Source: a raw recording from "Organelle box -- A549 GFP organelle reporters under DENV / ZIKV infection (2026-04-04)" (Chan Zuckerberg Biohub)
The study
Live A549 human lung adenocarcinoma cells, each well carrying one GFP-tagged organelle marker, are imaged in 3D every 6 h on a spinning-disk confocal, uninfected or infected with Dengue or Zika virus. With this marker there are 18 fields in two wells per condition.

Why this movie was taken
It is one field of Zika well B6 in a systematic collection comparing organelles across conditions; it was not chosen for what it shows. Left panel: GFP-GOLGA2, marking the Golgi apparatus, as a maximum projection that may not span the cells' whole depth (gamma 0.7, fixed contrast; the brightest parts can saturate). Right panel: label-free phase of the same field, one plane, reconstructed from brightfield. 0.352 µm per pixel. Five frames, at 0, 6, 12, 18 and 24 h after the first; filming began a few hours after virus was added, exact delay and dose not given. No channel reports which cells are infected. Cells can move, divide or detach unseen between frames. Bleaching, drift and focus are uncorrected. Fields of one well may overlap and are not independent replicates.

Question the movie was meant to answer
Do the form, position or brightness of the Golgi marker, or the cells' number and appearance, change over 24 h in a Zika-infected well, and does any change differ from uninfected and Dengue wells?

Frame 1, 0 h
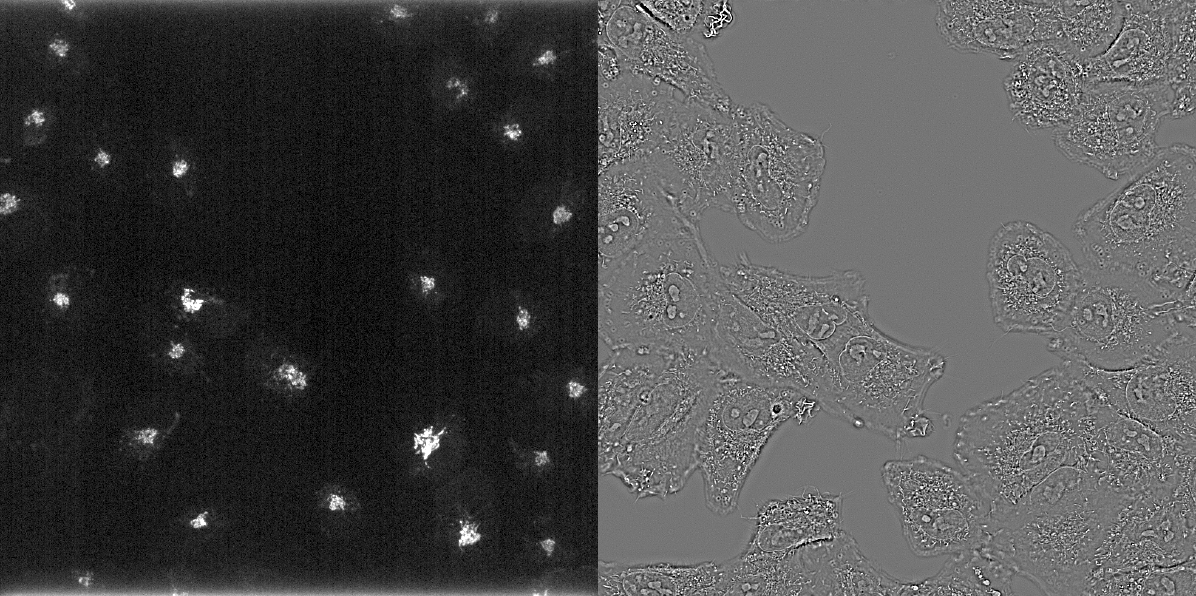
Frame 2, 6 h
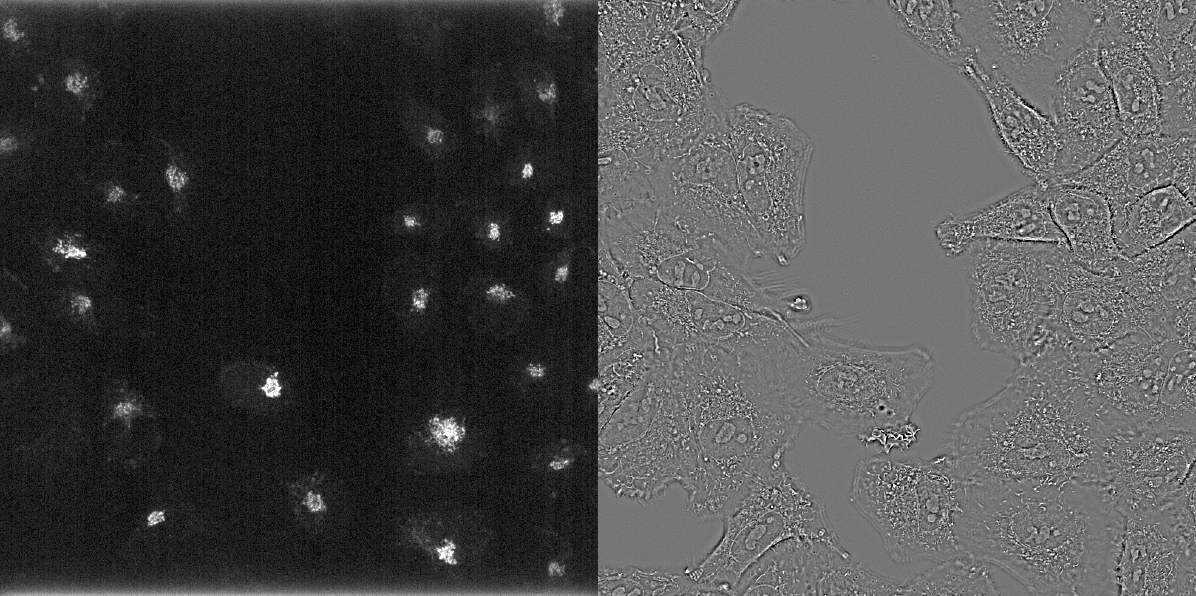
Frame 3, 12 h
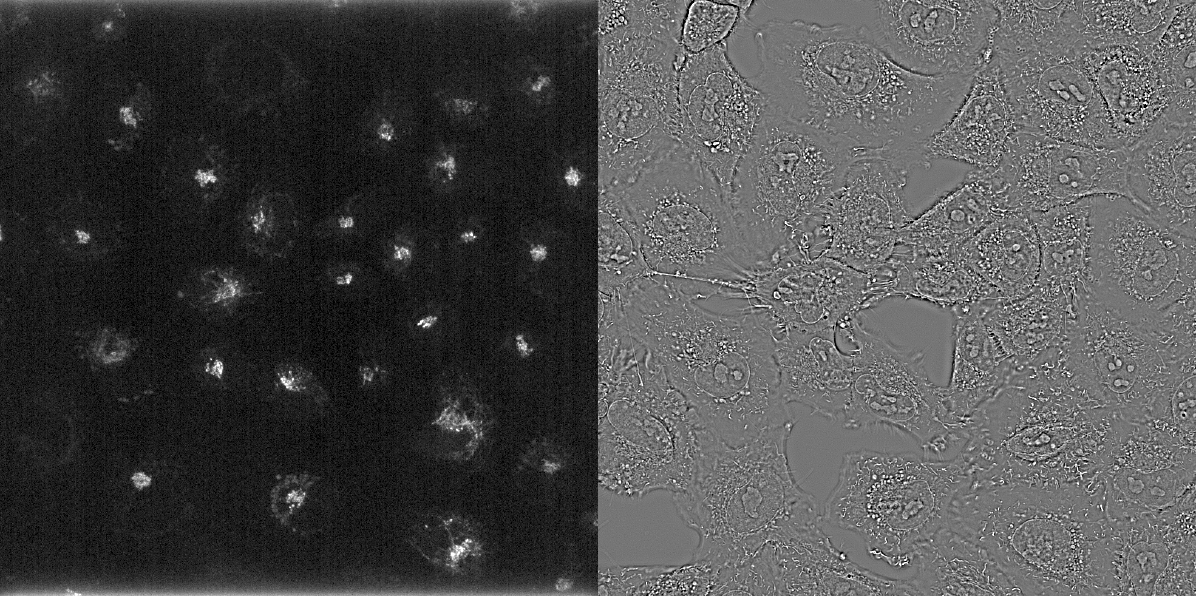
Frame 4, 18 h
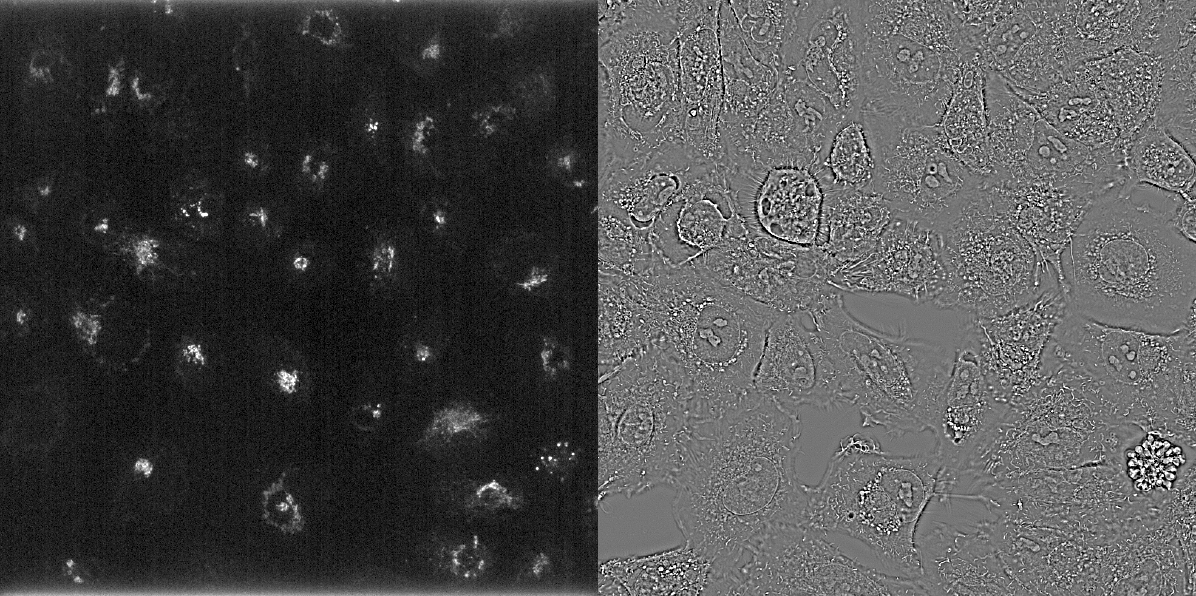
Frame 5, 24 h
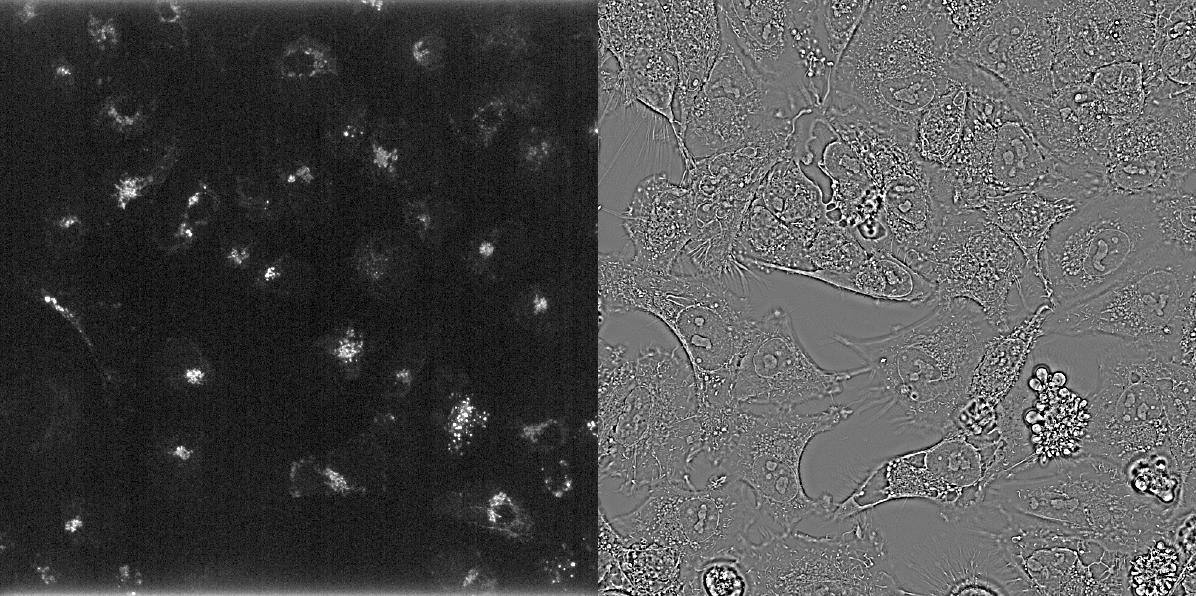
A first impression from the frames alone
The Golgi passes through a graded series before probable death: dense clump, meshwork, filamentous network, broad diffuse patch, then discrete puncta in a blebbed body. Seen: GOLGA2 in what is probably one cell is a dense clump at 0 h, a rounder meshwork at 6 h, a wide, dimmer strand network at 12 h and a faint, streaky patch at 18 h. At 24 h a blebbed body at nearly the same site holds separate bright puncta. Inference: the ribbon loosens many hours before collapse, so early loosening might mark cells that will die. Established: caspases can cleave golgins, but that usually accompanies apoptosis rather than preceding it by 12 h. Cell identity across 6 h gaps is probable, not certain, and this is one cell.

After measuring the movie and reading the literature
Golgi spreads in one cell before probable death
In a Zika-treated well, one bright cell's Golgi spread into a dim network by 12 h and a blebbing body with bright dots stood at its place at 24 h, but of eight spread-Golgi cells whose fate could be followed only this one ended that way, so spreading did not forecast death.

The tests that would settle this claim, infection and caspase reporters with dense tracking, cannot be run on these data, and the fate tests that could be run came out against it.

The sequence itself is real in one cell. GOLGA2 is a dense clump at 0 h, a meshwork at 6 h, strands round the nucleus at 12 h and a dim streaky patch at 18 h, when phase shows a flat, attached cell with an intact nucleus. At 24 h a blebbed body with bright puncta stands 2.4 µm from that patch. The area holding half the signal grows from 31 to 52 µm², then returns to 31 as puncta form. Neighbours stay sharp, so focus is not the cause; saturation and a projection that may miss depth could account for part of the brightness change as the cell flattens and rounds. The body is probably the same cell, though 6 h gaps forbid certainty.

Does spreading forecast death? Of 12 spread Golgi at 12 h in two Zika fields, one became a blebbed body by 24 h, seven have probable live successors and four could not be followed. Two in the other Zika well were as spread as this one and remained flat and alive; they look like sisters, so they are one strong counter-example. Looking backwards, six other blebbed bodies came from Golgi of average spread (median percentile 0.51), for instance an ordinary clump at 12 h in the sister field. The counts are small and hand-picked; they fail to support the forecast rather than exclude any effect.

Across fields, median Golgi radius rises from 0 to 18 h in three of three Zika fields (p = 0.035, 0.006, 0.054) and not in one Dengue or two uninfected fields; dimming the images does not reproduce it. But pooled Zika and uninfected cells do not differ at 18 h (p = 0.13), Zika fields started lower, the rise is partly lost at 24 h, and half-signal area does not show it. It is suggestive, from two Zika wells.

Dispersed GM130 in fixed Zika- and Dengue-infected cells is published (PMC8648732), and Golgi breakdown during or before death is reviewed in other settings (PMC4635215). What remains is the live order in one A549 cell. My inference is that loosening, possibly infection-associated, and later death-associated dispersal followed one another in a cell conspicuous for its brightness. The record reports no result and I found no paper for it.

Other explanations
1. Early loosening marks a cell committed to die (first reader's inference), about 8%. For: order in this one cell. Against: all 12 objects with A50 above 25 µm² at 12 h in two Zika fields (7 here, 5 in ZIKV_2) were followed by eye to 24 h: 1 blebbed (this cell), 7 with probable live successors (one retracted but attached), 4 not traceable or ambiguous (one gives way to two round, division-like cells; one lies by the bright image edge). Of the 3 above 45 µm², 1 blebbed and 2 stayed flat and spread to 24 h. Backwards: seven blebbed bodies with a Golgi within 7 µm one frame earlier had A50 percentiles 0.61, 0.97 (this cell), 0.29, 0.64, 0.59, 0.09, 0.43; the other six have median 0.51. By radius, percentiles are somewhat higher in some (0.77, 0.67, 0.79) but 0.31, 0.04, 0.13 in others. Five further bodies had no close predecessor. Caveats: picked by eye, nearest-object links, small n, 12 h follow-up; the ZIKV_2 pair look like daughters of one cell.
2. The body is a different cell, about 10%. Against: place, brightness, newly bare area. Not excludable at 6 h spacing.
3. Spreading from flattening, size or a large/polyploid cell rather than virus, about 15%. For: largest Golgi from the start; large cells in Dengue and uninfected fields have broad Golgi. Against: A50 grew about 1.7-fold in the same cell.
4. Focus, bleaching, projection or display, about 5% for the whole series. A maximum projection that may miss depth can change apparent size and brightness when a cell flattens or rounds, so part of the dimming and the 24 h rebrightening could be geometric. It does not easily turn a clump into strands and then puncta while neighbours stay sharp.

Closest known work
Nearest opened: PMC8648732: Zika and Dengue infection disperse or expand GM130 (= GOLGA2) in Vero, BHK-21 and mosquito cells fixed at 48 h, with raised GOLGA2 mRNA in BHK-21 at 24 h. Same: marker, viruses, direction. Differs: fixed, other cell lines, no single-cell fate. Left as new: only the live order of forms in one A549 cell.
PMC4635215 (opened, passages): review; golgin cleavage in apoptosis, and Golgi fragmentation preceding death in stressed neurons, with rescue. Same: early dispersal before death. Differs: no flavivirus or A549 in the passages read.
PMC9431523 (opened, passages): Zika cytopathic effect in A549 by impedance. Same: cells and virus. Differs: no Golgi in the passages read.
PMC6992570 (abstract only): HSV-1, GM130, Golgi stress and apoptosis. Differs: virus and cells.
PMC7925091 (abstract only): Golgi fragmentation by hepatitis C virus. Differs: no fate link in the abstract.
PMC7600424 (abstract only): live reporters of enterovirus membrane remodelling with Golgi markers. Differs: virus.

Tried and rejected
Automatic detection of dying bodies from phase roughness was rejected: it flagged cell edges and live granular cells, so bodies were picked by eye for a check. Fixed-window measures include neighbours; segmented objects were preferred. Median A50 does not show the field-wide Zika change; the radius does, so it depends on the measure. Fraction with radius above 4 µm is noisy: uninfected fields reach 0.34 and 0.41 at single times. Pooled Zika against uninfected at 18 h is not significant. No comparison of death rate in compact-Golgi cells with the same follow-up was made, so no relative risk can be given.

